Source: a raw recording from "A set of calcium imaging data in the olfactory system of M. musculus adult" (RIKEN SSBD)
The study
In vivo two-photon GCaMP imaging of sensory neuron cell bodies, their axon terminals in olfactory bulb glomeruli, and mitral/tufted cells, comparing activity during nasal airflow and during odors at several dilutions.

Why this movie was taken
It is one recording of a series pairing odor dilutions with periodic or continuous nasal airflow, and was not chosen for what it shows. It shows the olfactory bulb of a living mouse, mitral/tufted cells (dendrites in glomeruli, inferred); GCaMP variant not recorded. Odor: valeraldehyde 1:100000; airflow: periodic, one artificial sniff per 0.6 s (both inferred). Stimulus times are not recorded; the first of six presentations is put at about 48 s, inferred from sampled trials of the series. Both panels show the same 509 x 24 µm strip, 0.66 µm per pixel. Top: fluorescence, fixed contrast. Bottom: dF/F against the mean of 41-46 s (black no change; red +30%, yellow +80%, white +150% or more; blue -25%, cyan -50%), blurred by 4 µm. 188 frames, 0.106 s apart, each the mean of 3 scans, cover 41.0-60.8 s of a 315 s recording. Motion and bleaching are not corrected; detector offset is not subtracted.

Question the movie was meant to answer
Does the calcium signal change with the sniff cycle or around the inferred odor time, and if so where, when and in which direction?

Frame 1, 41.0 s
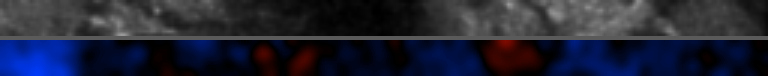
The tissue is the input layer of the olfactory bulb, where mitral and tufted cells each send a dendritic tuft into a glomerulus. There the tuft receives glutamate from sensory axons that share one odorant receptor, while periglomerular and short-axon cells shape or inhibit that input. GCaMP in the tufts brightens when calcium enters during synaptic drive and spiking. In other work, air moving through the nose drives rhythmic activity in sensory neurons even without odor, at least partly because the neurons are mechanosensitive [PMC7378796], so artificial sniffs alone can pace these tufts. The experiment asks how a very dilute aldehyde changes that activity: it could add excitation, shift its timing or recruit inhibition.

The resting labelling is uneven: mottled, bright neuropil, probably several glomeruli, flanks a dim stretch that may be a gap, a vessel or poorly labelled tissue. No odor is expected yet. Even so, the probable glomerulus at one end of the strip sits roughly a fifth below its 41–46 s mean, while a narrow territory beside the brightest neuropil, beyond the dim stretch, is slightly above its own. Because that mean includes high and low moments, the low end is probably a trough in ongoing activity rather than proven inhibition. The two small raised spots in dim tissue are less trustworthy, since low fluorescence inflates dF/F. One frame cannot show sniff locking.

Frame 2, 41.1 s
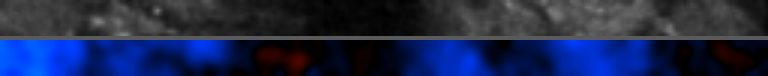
Calcium falls together across much of the labelled neuropil: the probable glomerulus at the near end sinks further, to over a quarter below its mean, the neighbouring tufts follow, and the bright neuropil beyond the dim stretch drops from just under its mean to nearly a fifth below. The far-end tissue stays near baseline, so the change is not uniform. With no odor expected yet, a shared trough between sniff-driven inputs is one reading, with calcium being cleared from the tufts as sensory glutamate release pauses. One frame interval cannot establish that.

The drop is only about 10% of the mean in 0.1 s, a modest step for an indicator that may already have been decaying. The tissue has not slid sideways appreciably between these frames, so lateral movement is not needed to explain it; a small change in focal depth cannot be excluded. The narrow raised territory beside the bright neuropil falls with the rest, but from a higher level, as it would if its calcium had peaked a little later in the cycle. Recurrence near every 0.6 s would favour sniff pacing.

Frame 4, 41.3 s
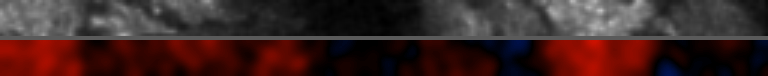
Calcium rebounds in the tufts within about 0.2 s, as expected if a fresh volley of sensory glutamate ended the trough. The near-end glomerulus climbs from over a quarter below its mean to about a sixth above, and the bright neuropil beyond the dim stretch swings from nearly a fifth below to nearly a fifth above. Both gain about the same amount by 41.2 s and are high together now; the near-end glomerulus merely starts from a deeper trough, so these frames do not show either one leading. Tissue just beyond the dim stretch is less advanced, and the far end barely changes, so the drive is not equal in every territory.

The rise fills sharply bounded territories while the bright puncta and dark borders stay in place, which fits local calcium entry better than movement. No odor is expected yet; airflow-driven input is the likeliest source, with spontaneous bursting an alternative. One trough-to-peak swing fits a 0.6 s cycle but does not establish it.

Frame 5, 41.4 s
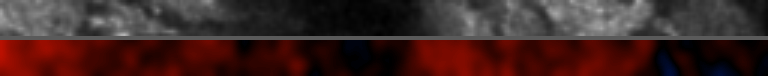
The tufts just beyond the dim stretch now join the rebound. They rise from near their mean to roughly 15% above it, while the bright neuropil farther along is already easing from nearly a fifth above to about a tenth. The near-end glomerulus stays raised. In this one sniff, calcium therefore peaks a frame later in these tufts than in the bright neuropil, and the two probably belong to different glomeruli.

The size of the delay is uncertain: with fewer than six frames per sniff, a difference of one frame can come from a true lag of much less than 0.1 s. A common airflow volley could drive both, and any real lag could reflect sensory neurons that are recruited more slowly or early periglomerular inhibition holding the tufts back; the movie cannot separate these. A small focal shift could also add to the rise in this dimmer tissue. The far end remains near baseline, which argues against a uniform brightness change.

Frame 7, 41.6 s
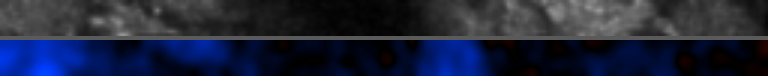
Calcium falls again in the tufts, starting the next trough about 0.5 s after the one at 41.1 s. This first recurrence fits airflow-paced input at 0.6 s per sniff, with calcium cleared as sensory glutamate release pauses, but two troughs do not prove locking.

The near-end glomerulus falls first, from about a sixth above its mean to slightly below at 41.5 s and roughly a fifth below now. The tufts just beyond the dim stretch drop to their mean by 41.5 s, whereas the bright neuropil farther along stays raised through 41.5 s and ends only slightly low. Having risen late, those tufts fall early, so a fixed delay does not describe them in this sniff. A briefer response, from shorter sensory input or stronger periglomerular inhibition, is one possibility, but samples 0.1 s apart are too coarse to measure its width. Borders and puncta hold their places, although a small, breathing- or pulse-related focal shift is not excluded. The far end again barely changes.

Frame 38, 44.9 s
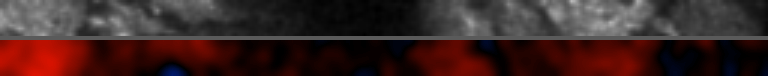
The tufts have kept cycling between calcium entry and clearance for three more seconds with no odor expected, which strengthens airflow pacing as the explanation. The near-end glomerulus reaches a trough close to every 0.6 s, near 41.6, 42.3, 42.9, 43.4, 44.1 and 44.7 s, and swings from about a fifth above its mean to a fifth or more below. A companion recording of the same strip under continuous airflow shows no comparable rhythm before odor, so heartbeat, tissue pulsation or a free-running burst rhythm are poor alternatives.

The near-end glomerulus leads the rise, with both territories beyond the dim stretch following. Averaged over the pre-odor sniffs, the near end leads by about 0.05–0.07 s, so the order is a steady property; the slower territories may receive later sensory input or be held back by inhibition. Response size is less steady: the tufts just beyond the dim stretch average about 25% above their mean at 44.4 s, more than in their neighbouring sniffs, so their input or local inhibition may vary, although coarse sampling adds to that. The far end remains nearly flat, perhaps because its receptor type responds little to airflow.

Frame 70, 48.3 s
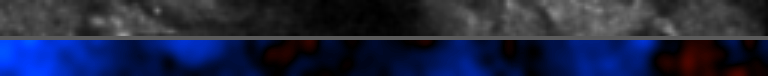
The tufts still complete one calcium rise and fall per sniff, with no sustained odor response up to now. The near-end glomerulus is at troughs of roughly a quarter below its mean at 47.7 s and again now, 11 and 12 sniff periods after the 41.1 s trough, so its phase has held.

Within this sniff the glomeruli differ. The near-end one peaks at 47.9–48.0 s, only about 11% above its mean. The bright neuropil beyond the dim stretch averages nearly 30% above its mean at 48.0 s, and about 40% in its brightest part, against earlier highs of about a fifth, while the tufts beside it rise later and weakly. Its sharp border argues for a local calcium gain. It is back to about a tenth below its mean now, so the gain is brief and ordinary sniff-to-sniff variation is the simpler reading; an early effect of the dilute aldehyde is possible, but the onset is only inferred.

The far end is not flat, as I said earlier: it dips by about 10% at 47.8 s and rises slightly around 48.2 s, suggesting weak, late input, though a small focal shift could contribute.

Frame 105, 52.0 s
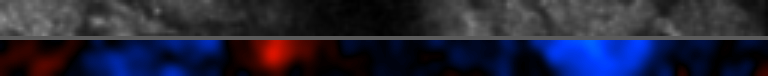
The tufts fire a large calcium response soon after the inferred odor time, then undershoot. From one frame to the next at about 48.9 s, the tufts on both sides of the dim stretch start to rise together. By 49.2–49.3 s the bright neuropil averages roughly 140% above its mean, the tufts beside it about 125–130%, and a patch on the near side of the dim stretch about 115%. Calcium partly clears by 49.5 s, peaks again at 49.7–49.8 s, and is gone by 50.1 s. The two peaks are about one sniff period apart. Strong, shared sensory drive by valeraldehyde is the likeliest cause, although the stimulus time is not recorded. The second peak is lower, most of all in the narrow territory beside the bright neuropil, where it halves; adaptation or recruited inhibition could explain that.

The response is selective. The near-end glomerulus keeps its ordinary sniff rhythm, reaching only about 30% at 49.2 s, and the far end barely moves. Neighbours that ignore the odor show that this is not a field-wide brightness change.

The responding tufts then sink, to over a quarter below the mean in the bright neuropil at 50.6 s. That neuropil still cycles with each sniff, but around a level about 15% low; it barely exceeds its mean at 51.6 s and is over a quarter below at 51.9 s. The narrow territory beside it hardly undershoots. Local inhibition, weaker sensory release or intrinsic hyperpolarization could each lower the level.

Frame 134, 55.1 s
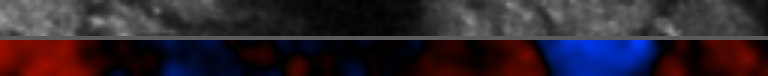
The tufts still take in and clear calcium once per sniff, now about five seconds past the end of the large response. The undershoot in the bright neuropil beyond the dim stretch is easing: its average over a sniff is about 15% below the mean near 52–53 s and only about 5–10% below in the later sniffs. Recovery over seconds fits fading inhibition or recovering sensory release, and the movie cannot choose between them. Meanwhile the near-end glomerulus keeps its swing, from about 11% above its mean at 54.6 s to over a quarter below at 54.9 s, 23 sniff periods after the first trough, and rebounds by 55.1 s.

Peaks in the bright neuropil are still small, about 5% up at 53.5 s and nearly 10% at 54.6 s, with a sniff at 54.0 s that fails to reach the mean. It is about a quarter down at 54.9–55.0 s and still about 15% below now, when the narrow territory on one side and the far end on the other are already slightly up. Opposite states across sharp borders favour glomerulus-specific drive or local inhibition over a shared focal shift.

The far end rises only slightly with sniffs. The dim-gap rise at 52.0 s has faded, so it was probably a brief fluctuation.

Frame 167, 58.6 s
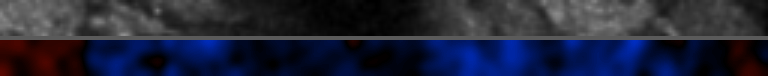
The tufts still take in and clear calcium once per sniff, but the glomeruli differ in how high they peak. The near-end glomerulus reaches about 12% above its mean at 58.1–58.2 s and falls to about a quarter below at 58.5 s, 29 sniff periods after the first trough. The bright neuropil beyond the dim stretch keeps a muted cycle: its peaks lie between 1% and 8% above the mean from 55.2 to 57.6 s, and the one at 58.2 s only approaches it before calcium sinks nearly a fifth below. Its average now stays about 2–12% low from sniff to sniff without a steady trend, so most of the undershoot after the large response has passed. Slightly weaker sensory drive or lingering inhibition could hold its peaks down; slow focal drift or bleaching could account for part, since the near end also sits a few percent low.

The tufts beside it, which I treated as one territory, split at a sharp border: those nearest the dim stretch peak about 15% up at 58.3 s, while those next to the bright neuropil barely pass their mean. They may belong to separate glomeruli.

Part of the far end rises about 20% at 58.3 s, later than the near end. A local gain in one sniff argues against a uniform loss of signal, but it is too brief to show a lasting change there.

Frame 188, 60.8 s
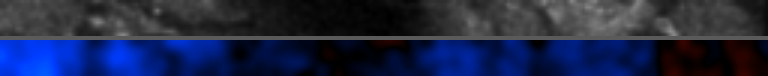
The tufts still take in and clear calcium once per sniff, and the bright neuropil beyond the dim stretch regains a strong peak. It swings from over a quarter below its mean at 60.3 s to about 15% above at 60.6 s, close to its highs before odor. Its peaks remain uneven, reaching about 10% at 58.8 s but staying below the mean at 60.0 s, so this is a recovered capacity rather than a steady return. Bleaching or steady focal drift alone would not reverse this way; varying sensory drive or local inhibition probably sets the peak. Averaged over this last full sniff, the neuropil is no lower than the near-end glomerulus, so little of its own undershoot is left.

The near-end glomerulus leads again: its 60.3 s trough falls 32 sniff periods after the first, it peaks at 60.5 s, and it is already deep in the next fall at 60.8 s. The tufts just beyond the dim stretch rise only weakly at 60.7 s, and the far end is near its mean as the others empty, consistent with weak or later input.

Airflow pacing is well supported. The large response at 49–50 s stands far outside these sniff-driven swings and is most likely the odor, though one presentation with an inferred onset does not prove it.

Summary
In each glomerulus, mitral/tufted tufts receive glutamate from sensory axons, and local interneurons shape that input. Before odor, calcium entered and cleared once per 0.6 s sniff in most labelled tufts. The near-end glomerulus did this in every cycle, from about a quarter below its mean to 10–25% above it. The others followed it by about 0.04–0.1 s, in an order that stayed the same before and after odor.

From about 48.9 to 50.0 s, tufts on both sides of the dim stretch fired a large response with two peaks, at about 49.2 and 49.7 s. It averaged roughly 140% then 120% above the mean in the bright neuropil, 125–130% then 70–100% in the two territories beside it, and 115% then 97% in a patch on the near side of the dim stretch. The near-end glomerulus, at most 30% up, kept its sniff rhythm, and the far end hardly changed. The bright neuropil then fell over a quarter below its mean and averaged about 15% low until 53 s, returning most of the way over the next seconds. My guess is that strong sensory drive was followed by inhibition or reduced release.

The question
Yes, on both counts, with the odor time inferred. Calcium follows the sniff cycle: the near-end rhythm has a period of 0.60 s, and it is absent before odor when the same strip receives continuous airflow. Around the inferred odor time, calcium rises strongly in some glomeruli and not in others, about a second after 48 s, then falls below its mean. The earlier peak of nearly 30% at 48.0 s may be ordinary variation.

An odor response is the likeliest reading. The continuous-airflow recording shows a similar response in the same tufts, starting about 0.3 s earlier by the same clock. One presentation per recording, with no stimulus record, cannot prove it. The tissue did not slide sideways appreciably and neighbours stayed calm, so movement is an unlikely cause, though changes in depth cannot be measured.

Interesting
1. The two odor peaks are about one sniff apart, but they do not depend on sniff pulses: under continuous airflow the same tufts also peak twice, about 0.6 s apart. Pulsed odor delivery or a circuit rhythm is therefore as good an explanation as sniff-by-sniff sampling. I am confident of both doublets, not of the cause. Recording the odor concentration at the nose, and changing odor pulses and sniffs separately, would decide it.

2. Calcium undershoots for about 3 s in several responding territories, but hardly in the narrow one beside the bright neuropil, whose second peak had already halved. I am fairly sure of the drop and not of its cause. In other work, suppressed calcium in mitral/tufted tufts nearly always came with reduced glutamate input [PMC8059884], which favours weaker drive over direct inhibition. Repeat presentations, glutamate imaging and blocking GABA receptors would test this.

3. Airflow drive and odor drive are distributed differently. The near-end glomerulus has the strongest sniff rhythm and little odor response, while the bright neuropil has both. Receptor identity could set the two separately. I am fairly confident of the contrast in this strip; testing other odors and flow rates would show whether it is general.

